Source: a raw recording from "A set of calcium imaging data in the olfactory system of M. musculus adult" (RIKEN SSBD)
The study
The authors use in vivo two-photon GCaMP imaging in adult mice to compare activity during nasal airflow and during odors at several dilutions, in sensory neuron cell bodies, their axon terminals in glomeruli, and mitral/tufted cells.

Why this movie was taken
It is one trial of a series that also includes odor trials such as amyl acetate; here the stimulus is an increase in nasal airflow (rates unknown). The strip crosses olfactory bulb glomeruli; the labelled structures are inferred to be mitral/tufted cell dendrites. The GCaMP variant is not recorded. Artificial sniffing runs at one cycle per 0.6 s (inferred). Stimulus times are not recorded; onset at about 43 s is inferred from sampled trials of the series, and the end is unknown. Both panels show the same 505 x 24 µm strip, 0.66 µm per pixel. Top: fluorescence in gray. Bottom: dF/F against the mean of 36-41 s, blurred: black no change; red, yellow, white increasing rises; blue, cyan decreases. There are 253 frames 0.111 s apart, each the mean of 3 scans, covering 36.0-63.9 s of a 70 s recording. There is no motion or bleaching correction, so movement can mimic signal changes.

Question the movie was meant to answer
Does calcium signal in the glomeruli change when nasal airflow increases, and if so where, when and in which direction?

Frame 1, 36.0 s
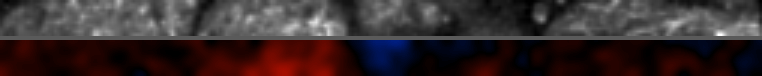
The strip crosses several olfactory bulb glomeruli, the round tangles of neuropil where axons of sensory neurons sharing one odorant receptor contact the dendritic tufts of mitral and tufted cells. The GCaMP signal here probably comes from those tufts, so it reports postsynaptic calcium driven by sensory input and shaped by local inhibition from periglomerular and short-axon cells. Four textured patches of neuropil, separated by darker gaps, look like glomeruli. A thin seam sets off the narrow end of the first, and the third has two lobes, so either patch may hold more than one glomerulus. A small ring-shaped profile in the gap before the fourth may be a juxtaglomerular or tufted cell body.

In other work, many sensory neurons respond to the mechanical force of airflow as well as to odorants, and airflow-driven signals appear in about half of the glomeruli at the axon level and in more at the mitral level (PMC13116878). The trial asks whether stronger airflow excites these glomeruli, suppresses them, or both.

The tissue is now at baseline, about 7 s before the inferred onset, but it is not silent. The second glomerulus sits clearly above its own 36–41 s mean, while part of the neighbouring third sits below it; the rest stay close to theirs. Artificial sniffing may be driving these glomeruli in different phases, though slow spontaneous fluctuation or tissue movement could give the same picture in a single frame.

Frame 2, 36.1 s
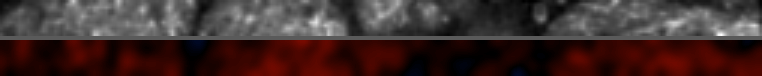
The glomeruli are still fluctuating at baseline, and their earlier differences have largely evened out. Within 0.11 s, about a fifth of an inferred sniff cycle, the second glomerulus falls slightly toward its mean. The third swings most: its near side, facing the second, goes from about 6% below its mean to about 7% above. The fourth rises more modestly and the first only a little.

The gaps between glomeruli stay close to their means, so the rise is mostly in the neuropil, as expected if sensory input during a sniff were raising calcium in the tufts. The third's near side rises as a whole while the strip moves by less than 0.1 µm, so a sideways shift is an unlikely cause. The second falling as the third rises is what different sniff phases would predict, with the third's tufts driven later. One step cannot establish that; it needs a repeat about every 0.6 s. The inferred airflow step is still about 7 s away.

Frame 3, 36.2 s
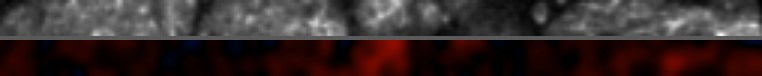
The glomeruli are still at baseline and no longer vary together. The first and second settle close to their means, while the side of the third next to the second climbs further above its own, to about 12%. The fourth becomes patchy, with one small region standing out. The third has now gone from below its mean, to above, to clearly above over three frames. That steady climb looks like a calcium rise in its tufts, out of step with the second glomerulus, which has been falling, as different sniff phases would predict.

The evidence is still less than half a sniff cycle. The strip stays in place to within about 0.1 µm, so sideways movement cannot account for one glomerulus rising while its neighbour falls, though a change in focus is harder to exclude. This is resting variability against which any airflow response must be judged.

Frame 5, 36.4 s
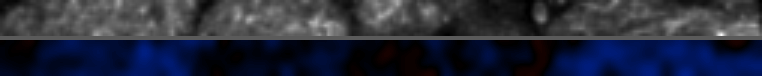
The glomeruli swing together from slightly above their means to below them, probably as calcium in the inferred mitral/tufted tufts decays between bouts of sniff-driven input. Over 0.22 s the first and fourth glomeruli fall furthest and the second dips more weakly. The third falls last: its side next to the second is still raised midway, when the others have already dropped, and only then returns close to its mean. Its rise thus spans three frames, as expected of a later sniff phase.

The dark gap before the fourth glomerulus changes less, so the fall is mainly in neuropil. The strip does not shift measurably sideways, although a slight change in focus could still dim neuropil unevenly. If artificial sniffing paces this swing, the first and fourth should recover within about 0.3 s. The fall precedes the inferred airflow step by over 6 s, so it is not suppression by that step.

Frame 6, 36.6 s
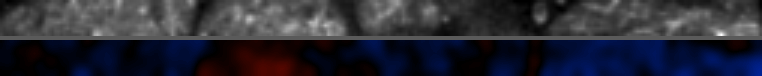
The second glomerulus rebounds on its own: its tufts probably take in calcium again as sensory input returns with the next artificial sniff. In about 0.11 s its core and the side toward the first glomerulus go from slightly below their mean to slightly above. The first glomerulus recovers only about half of its fall, the third slips slightly below its mean, and the fourth stays low.

The second glomerulus was also raised, with part of the third low, at 36.0 s, about one inferred sniff cycle ago. This is the first hint of the repeat that different sniff phases predict. The fourth was near its mean at 36.0 s but is low now; because this frame falls just short of a full 0.6 s cycle, its tufts may simply not have begun to rise again. One repeat is not yet a rhythm.

The strip has stayed in place to within about 0.1 µm, so movement locked to breathing or pulse is unlikely to produce this sequence. All of this is still baseline, over 6 s before the inferred airflow step.

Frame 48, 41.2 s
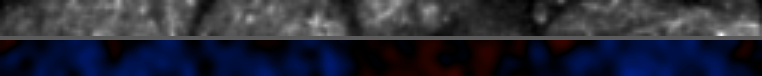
The glomeruli are still at baseline, and their calcium is now clearly paced by the artificial sniff, with each glomerulus keeping its own phase. Through the past 4.6 s they pulse about every 0.6 s, strongest in the fourth, where pulses swing roughly 8% either side of the mean, and weakest in the second, at about 5%. Over the cycle ending here, the second glomerulus starts to rise first, while most of the fourth is still low. The first and fourth follow, and the third peaks last, staying raised as the others fall back below their means. This is the order seen around 36 s. On average the first and fourth follow the second by almost 0.1 s and the third's near side by about 0.16 s.

Probably each sniff drives sensory input to the tufts at a delay set by receptor type and local inhibition, and calcium clears before the next one. The strip moves only a few hundredths of a micrometre with the sniff, too little to explain these pulses. The ring-shaped profile behaves differently, brightening around 37.5 s and dimming by 40 s with little sniff rhythm, so it probably follows activity of its own.

No glomerulus has shifted lastingly from its 36–41 s mean, as expected about 2 s before the inferred airflow step. A response must therefore exceed this swing or outlast a cycle.

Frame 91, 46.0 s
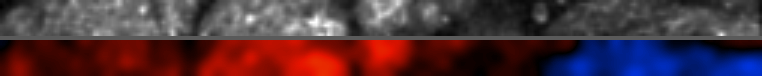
The glomeruli split abruptly into excited and suppressed groups at about 43.2 s, the expected response to the airflow increase inferred at about 43 s. The first glomerulus and the near side of the third jump first, within about 0.2 s. The second follows 0.1–0.3 s later, on its side toward the third before its side toward the first. The first and third peak near 44.0 s at about 40% and 60% above baseline, and the second climbs over three sniffs to nearly 60% at 44.4 s. The fourth drops within about 0.1 s of the first excitation and goes on sinking. By 46.0 s the excited glomeruli have fallen well below their peaks yet stay above their means through a whole sniff cycle, while the fourth stays below its own.

Sniff pacing persists on top of the shift: in the latest cycle the second peaks first, then the first, and the third last. Probably stronger airflow drives more mechanosensitive input into some tufts, while the fourth is inhibited through periglomerular or short-axon cells or loses sensory drive. The near-simultaneous signs suit fast inhibition but do not prove it. The early decline fits sensory adaptation or growing local inhibition.

The changes follow borders between glomeruli, including a sharp one inside the third, whose far side rises little. The strip does not shift sideways by more than about 0.1 µm, so movement alone is unlikely.

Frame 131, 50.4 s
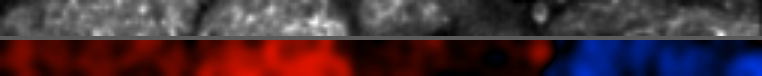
The split persists about 7 s after the airflow response began, but the excited glomeruli have settled from their onset peak to a lower plateau. The second falls most between 46 and 47.5 s, from sniff peaks near 45% to about 20% above baseline, and then holds. The first and the third's near side settle to similar levels, so the second no longer stands far above them. Across the latest sniff cycle the second falls from a strong peak to only slightly above its baseline mean, then recovers. The first and third follow it in the same order as before, and the first touches its mean between peaks. Excitation now appears mainly as enlarged sniff pulses, probably because adaptation or local inhibition has removed much of the calcium carried from one sniff to the next.

Most of the fourth stays about 11% below its mean, and its pulses shrink to about half their baseline size. Its tufts probably still receive sniff-driven input, reduced or shunted by sustained inhibition.

The ring-shaped profile brightens over about 0.5 s to a peak near 48.8 s, then stays raised. It keeps its shape while the strip barely shifts, so it is probably a cell body with a GCaMP-poor nucleus and a calcium rise of its own. It also rose around 42.3–43.2 s, before the glomeruli responded, so airflow need not be the cause; its cell type is unknown.

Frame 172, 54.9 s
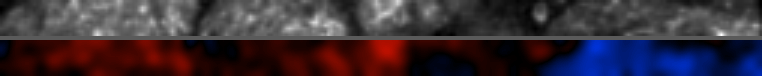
The response holds on a plateau: about 11 s after it began, three glomeruli are still excited and the fourth still suppressed, so the stronger airflow probably continues. Sniff peaks in the first and in the third's near side are as high as at 50.4 s, and the second still peaks about 20% above its baseline mean in the latest cycle. What sags slightly is the calcium left between sniffs: the second now drops to around its mean in the trough, just below on the side toward the first, and the first dips a little below its own. The order is kept, second first and the third's near side last.

Probably each sniff still drives these tufts strongly, while slow adaptation or local inhibition trims what carries over to the next. Their pulses remain larger than before the step, so airflow seems to raise the gain of the sniff response more than it lifts a steady level.

The fourth stays about 12% below its mean throughout, least so near the others' peaks, with pulses about half their baseline size. Both its level and its partners' are steady, which suits maintained inhibition or lost drive better than bleaching, although a slow change in focus is not ruled out. The ring-shaped profile stays mildly raised with little pulsing, compatible with slow calcium changes in a single cell.

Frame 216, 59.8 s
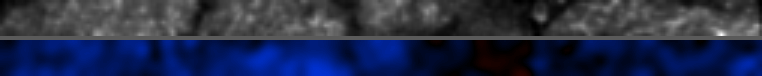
The response ends abruptly at about 55.3–56 s, probably because the airflow step stops, and the glomeruli are now in its aftermath. The first glomerulus and the third's near side lose their enlarged pulses and fall below baseline by 55.7 s. The second follows by about 56.1 s and sinks to its lowest, about 17% below its mean, near 57.5 s. The fourth recovers almost at once: by 55.9 s it pulses above its mean again, and its swings return to their baseline size. In the latest cycle the second and the near side of the third stay below their means, the first just reaches its own at its peak, and the fourth swings either side of its mean. Sniff timing survives: the second is least low first, the third last.

The fourth's recovery within a sniff or so makes one-way drift or bleaching an unlikely cause of its suppression; lost drive or inhibition that has now lifted fits better. The excited glomeruli probably undershoot because their sensory neurons remain adapted or local inhibition outlasts the input. The second's sniff pulses are also only about a third of their baseline size, which simple bleaching would not produce.

The far end of the fourth stays low when the rest recovers, so it may belong to another glomerulus. The ring-shaped profile loses its sustained rise only after about 59 s, so its calcium probably cleared on its own schedule.

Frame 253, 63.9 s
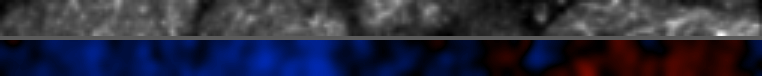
The glomeruli remain in the aftermath of the probable airflow step: the formerly excited ones stay depressed while the fourth has regained its baseline rhythm. The fourth rises well above its mean within about 0.1 s of a sniff and dips briefly below it, as it did before the step. Its average was back at baseline by about 60 s and has crept up to about 5% above it over the last 2 s. The second stays below its mean all cycle, as does most of the first, which nearly reaches its own at its peak. The third's near side recovers last, so sniff timing survives.

The fourth's tufts have probably been released from inhibition or regained their drive; a strong rebound would have come soon after release, and none is evident. The formerly excited glomeruli still carry adaptation or lingering inhibition. The second's undershoot has hardly eased in 8 s. Bleaching alone is unlikely to hold it down, since the fourth, imaged equally long, has not dimmed.

The ring-shaped profile has fallen below its baseline since about 60 s, while the neighbouring edge of the fourth keeps its brightness, so this is probably a calcium change in that cell rather than a shift of the tissue.

In this trial, then, airflow probably excited the second glomerulus and the third's near side most, the first somewhat less, and suppressed the fourth, all on top of continuing sniff-paced input. Repeats and recorded stimulus times would be needed to confirm it.

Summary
Each glomerulus gathers input from sensory neurons sharing one odorant receptor; GCaMP here probably reports calcium in mitral/tufted tufts, shaped by local inhibition. Before the step, all four glomeruli pulsed with the inferred 0.6 s sniff: the second first, the first and fourth almost 0.1 s later, the third's near side about 0.16 s later. At about 43.2 s the first and the third's near side jumped, and the second followed 0.1–0.3 s later. They peaked near 44.0 s (about 40% and 60%) and 44.4 s (nearly 60%). The fourth began to fall at about 43.3 s. By about 47.5 s the excited glomeruli had settled to a plateau averaging roughly 10% above baseline, carried mainly by enlarged sniff pulses, while the fourth stayed about 11% below with its pulses halved. At 55.3–56 s the response ended: the excited glomeruli fell below baseline and stayed there to 63.9 s, and the fourth regained its baseline level and rhythm within about a sniff.

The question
Yes. Calcium changed in both directions, beginning at about 43.2 s and ending at about 55.3–56 s: up most in the second glomerulus and the third's near side, somewhat less in the first, and down in the fourth. The changes far exceeded or outlasted the sniff-paced baseline swings. Abrupt onset and end, opposite signs, sharp borders between glomeruli and sideways shifts of only about 0.1 µm argue against bleaching and movement, although slow focus change was not measured. In an amyl acetate trial of the same strip the signs differ: the fourth is excited and most of the first suppressed, so suppression is not a fixed property of the fourth or of its place in the image. Airflow times are unrecorded, and one trial cannot prove that airflow was the cause.

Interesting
1. The second glomerulus peaks, falls to a plateau within about 3 s, then undershoots for about 8 s with sniff pulses only a third of their baseline size. Sensory neurons may adapt, or local inhibition may outlast the input. After longer odor exposure, glomerular habituation was traced to the sensory neurons (PMC4585128). Yet in the odor trial the second peaked higher and did not undershoot, so past excitation alone does not explain it. The time course is fairly certain, the cause is not. Imaging axon terminals and tufts together, with GABA receptors blocked, would help separate the two.

2. The fourth glomerulus falls within about 0.1 s of the first excitation and recovers within about a sniff of its end, with no clear rebound. This could be lateral inhibition, since short-axon cells link glomeruli and inhibit output neurons (PMC6565375), or reduced sensory drive. The pattern is fairly certain in this trial, the mechanism a guess. One could silence short-axon or periglomerular cells, or image the fourth's sensory terminals.

3. Sniff order survives the step, with the second early and the third late, while pulse size changes: larger in the excited glomeruli, halved in the fourth. At the onset itself the second lags, perhaps because the flow rose after its turn in that sniff. Airflow strength might thus be carried by pulse size while timing marks glomerular identity. I am fairly sure of the order and pulse sizes, less of their meaning; sniff-triggered averages at several airflow and sniff rates would test it.

